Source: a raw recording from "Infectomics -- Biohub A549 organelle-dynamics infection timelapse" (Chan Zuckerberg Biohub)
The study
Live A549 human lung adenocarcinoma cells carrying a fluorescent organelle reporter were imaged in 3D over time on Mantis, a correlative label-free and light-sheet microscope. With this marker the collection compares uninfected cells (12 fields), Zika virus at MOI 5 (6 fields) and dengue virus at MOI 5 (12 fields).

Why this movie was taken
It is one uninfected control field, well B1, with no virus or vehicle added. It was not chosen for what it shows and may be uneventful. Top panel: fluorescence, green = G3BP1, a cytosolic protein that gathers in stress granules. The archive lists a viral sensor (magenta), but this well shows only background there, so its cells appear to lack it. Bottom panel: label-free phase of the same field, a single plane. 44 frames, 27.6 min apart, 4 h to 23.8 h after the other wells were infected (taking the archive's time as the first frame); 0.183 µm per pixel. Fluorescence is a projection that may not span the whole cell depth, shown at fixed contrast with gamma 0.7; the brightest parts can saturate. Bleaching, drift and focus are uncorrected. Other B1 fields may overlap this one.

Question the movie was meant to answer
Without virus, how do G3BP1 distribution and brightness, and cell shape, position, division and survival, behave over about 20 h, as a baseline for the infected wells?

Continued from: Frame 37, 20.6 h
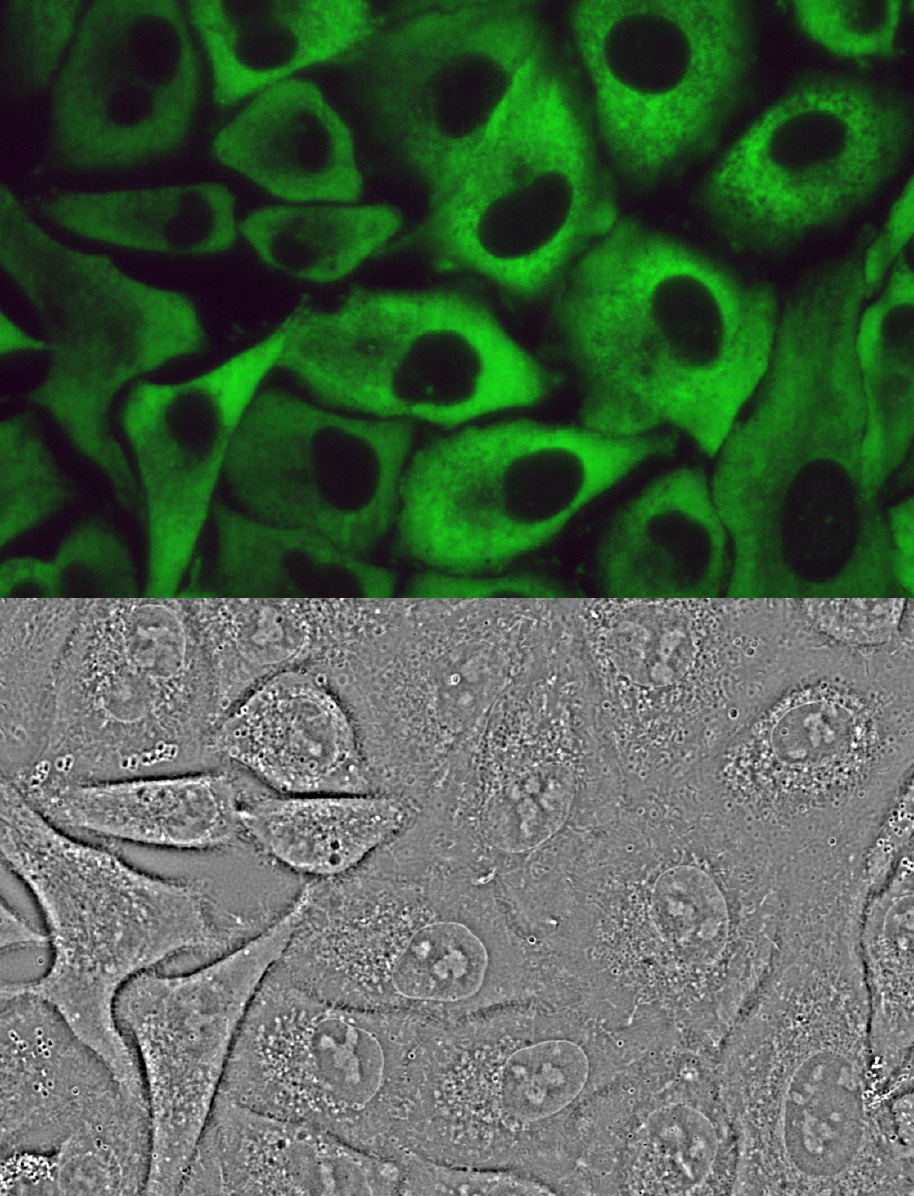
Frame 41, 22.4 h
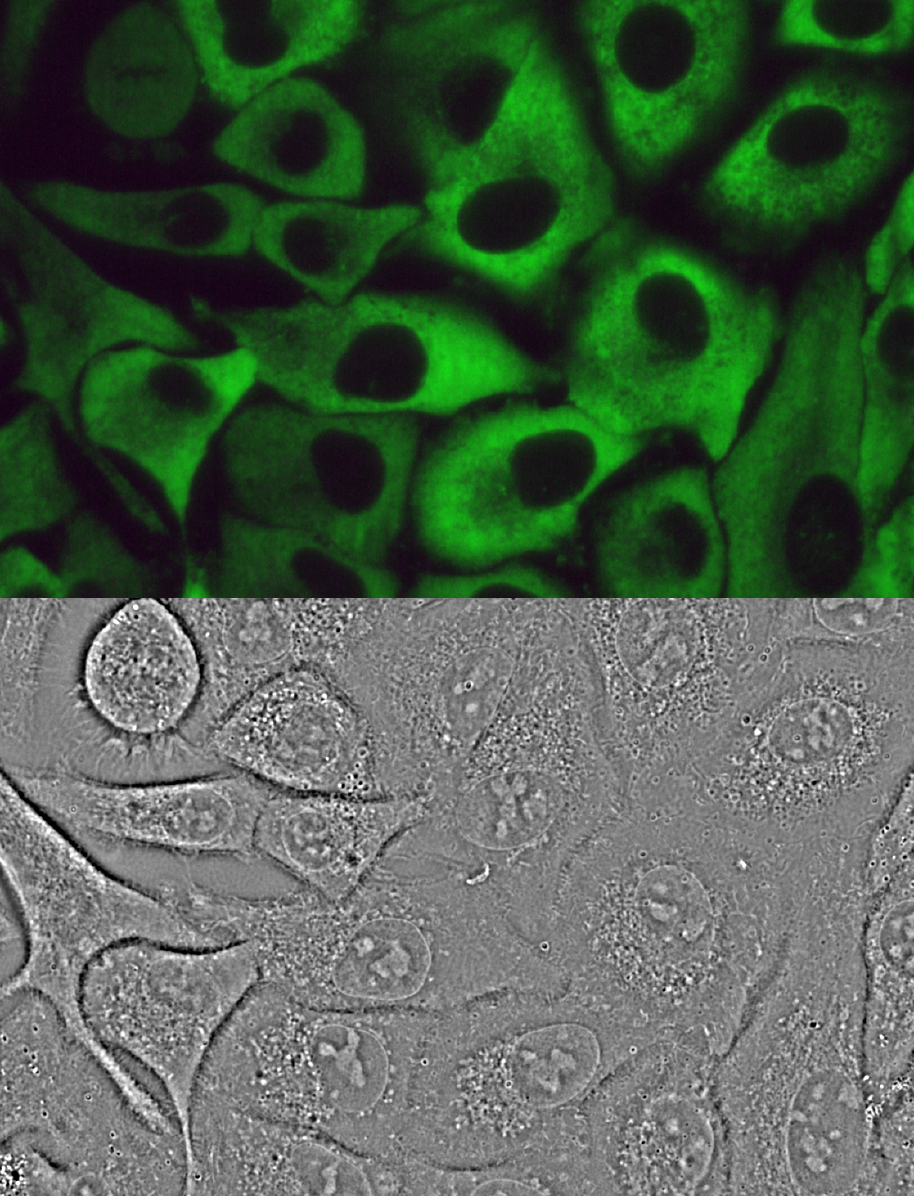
The upper-left cell is in mitosis. It keeps two adjoining G3BP1-poor nuclear areas until 22.0 h, so it has a bilobed nucleus or two nuclei. Both still exclude G3BP1 sharply then, while nucleoli are already indistinct in phase and the cell is still flat, so the envelope was probably intact in late prophase. By 22.4 h it is a sphere on short retraction fibres, so nuclear breakdown and rounding took under half an hour. A faint, jagged bar across its G3BP1-filled body is probably chromosomes gathering near metaphase. If there were two nuclei, both sets may share one spindle, but that cannot be resolved here.

The flat cell's daughters have spread and show nuclei with nucleoli, a thin boundary still separating them. The right one grows pointed corners that meet two neighbours.

The narrow cell's upper tip recoils and its lower end thins to a tether while its body widens against the binucleate cell, probably as contraction outpulls weak adhesions. The central cell then pushes a serrated, G3BP1-containing front past that tip into open space. Its nuclear notch and speck become inconspicuous. No stress granules form, even during mitotic entry.

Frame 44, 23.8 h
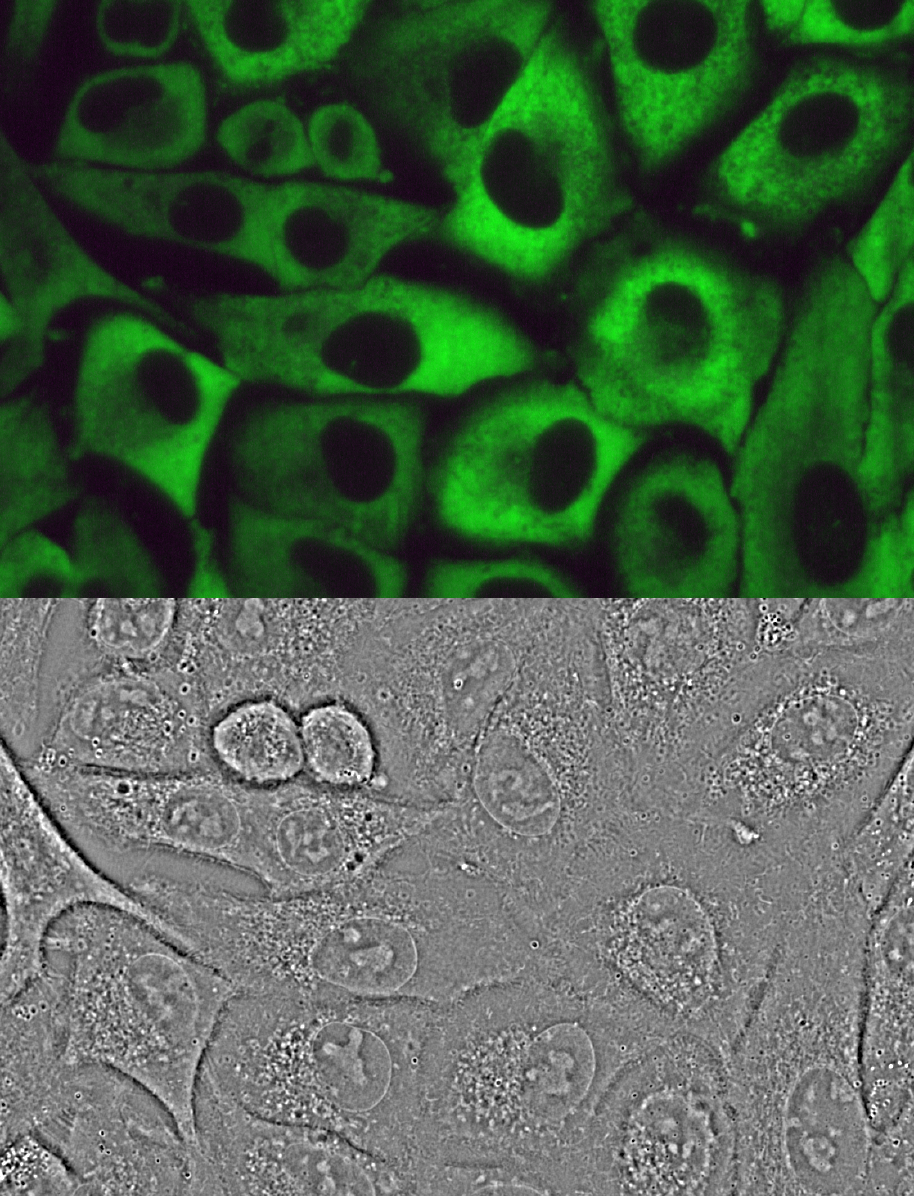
Two neighbouring cells finish dividing within an hour of each other. The upper-left sphere cleaves across its chromosome bar by 22.9 h, and the daughters flatten with G3BP1-free nuclei. Two daughters favour one bipolar spindle, though the more visible daughter's nucleus is lobed. Its neighbour is thickening with a nuclear shadow at 22.9 h, becomes a G3BP1-filled sphere with a faint central bar by 23.3 h, and is two compact daughters with small dim nuclei by 23.8 h. Nuclear breakdown through cleavage thus fits within about 55 minutes.

The flat cell's daughters lose the thin boundary between them and by 23.3 h share one outline with two nuclei, about three hours after cleavage. The zone between the nuclei becomes brighter, which favours overlapping margins, though a second failed abscission is possible.

The binucleate cell withdraws its long lower arm by 23.8 h, while the narrow cell flattens into the freed space, probably through retraction and contact release. The bright upper cell's oval nucleus turns faster, its long axis swinging about 45° after 23.3 h, suggesting cytoskeletal torque or reshaping.

As a baseline, this field shows repeated division, reversible migration and no evident death. G3BP1 remains diffuse except for isolated specks, and rounding alone does not trigger clear stress granules.

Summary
These A549 cells keep G3BP1 soluble in the cytosol and out of the nucleus while they crawl, divide and gradually fill open substrate. Cells cover roughly three-quarters of the field at 4.0 h, over 90% by 12.7 h and about 96% by 23.8 h, through spreading and division. Seven divisions are evident (about 5.4, 10.4, 11.8, 12.7, 20.1, 22.9 and 23.8 h), and another at the upper-right corner, near 20.1–20.6 h, is possible. Dividing cells retract or round up on retraction fibres, and G3BP1 floods the former nuclear space once the envelope breaks down, sometimes outlining a dim bar of probable chromosomes. Daughters exclude it again from re-formed nuclei, usually within about an hour. One early sister pair merges into a probable binucleate cell from 8.1 h. Edge cells repeatedly reverse polarity, and some protrusions shrink after contact, as contact inhibition would predict. Tethers release abruptly, probably when actomyosin tension exceeds adhesion. Between 13.7 and 19.2 h the sheet is quieter, with migration but no evident mitosis, although one border cell's retraction at 16.0 h is unexplained.

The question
The movie answers this partly: clearly for G3BP1 distribution and cell behaviour, less well for brightness. G3BP1 stays diffuse in interphase (4.0, 12.3, 17.8, 23.8 h) and through mitosis (11.4, 19.7, 22.4 h). Isolated specks occur, but their density does not rise, whereas it roughly doubles or more from its midcourse low by the end of a Zika and a dengue field, where bright granules appear. Brief granules could fall between frames or outside the projection. Cells differ severalfold in brightness. The field's mean signal ends close to where it began, while G3BP1-positive area grows by about a quarter, so signal per covered area falls by about a fifth. Spreading, bleaching or focus (15.5 h) could each explain that; saturation touches under 1% of the fluorescence area early and none later. Shape and position change greatly and often reversibly, especially at the open edge (7.7–9.5, 16.4–17.8 h). Divisions recur and no cell evidently dies, although border cells are incompletely followed. One field cannot establish population rates.

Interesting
1. The sisters born near 5.4 h share one outline from 8.1 h and move as a unit, their two nuclei together until at least 19.7 h. Failed abscission is probable; close overlap remains possible. The sisters born at 20.1 h also lose their boundary by 23.3 h, but a brighter band between their nuclei there favours overlap, so a shared outline alone is weak evidence. A membrane marker with a midbody marker would decide, and tracking would show how often it occurs without virus.

2. The upper-left cell carries two adjoining G3BP1-poor nuclear areas from 4.0 to 22.0 h, yet yields two visible daughters by 22.9 h. It may be a binucleate cell pooling its chromosomes on one bipolar spindle, or simply a cell with a bilobed nucleus; my confidence is low. Live DNA and centrosome labels, plus DNA content, would distinguish these.

3. The central cell's nucleus folds deeply at 17.8 h and largely reopens by 18.3 h, beside a dim, probable Golgi–centrosome patch and occasional G3BP1 specks. The reversibility is fairly secure; its cause, perhaps microtubule or actomyosin force, is a guess. Lamin and Golgi markers with nocodazole or blebbistatin would test it, and PABP or eIF3 co-staining would identify the specks.

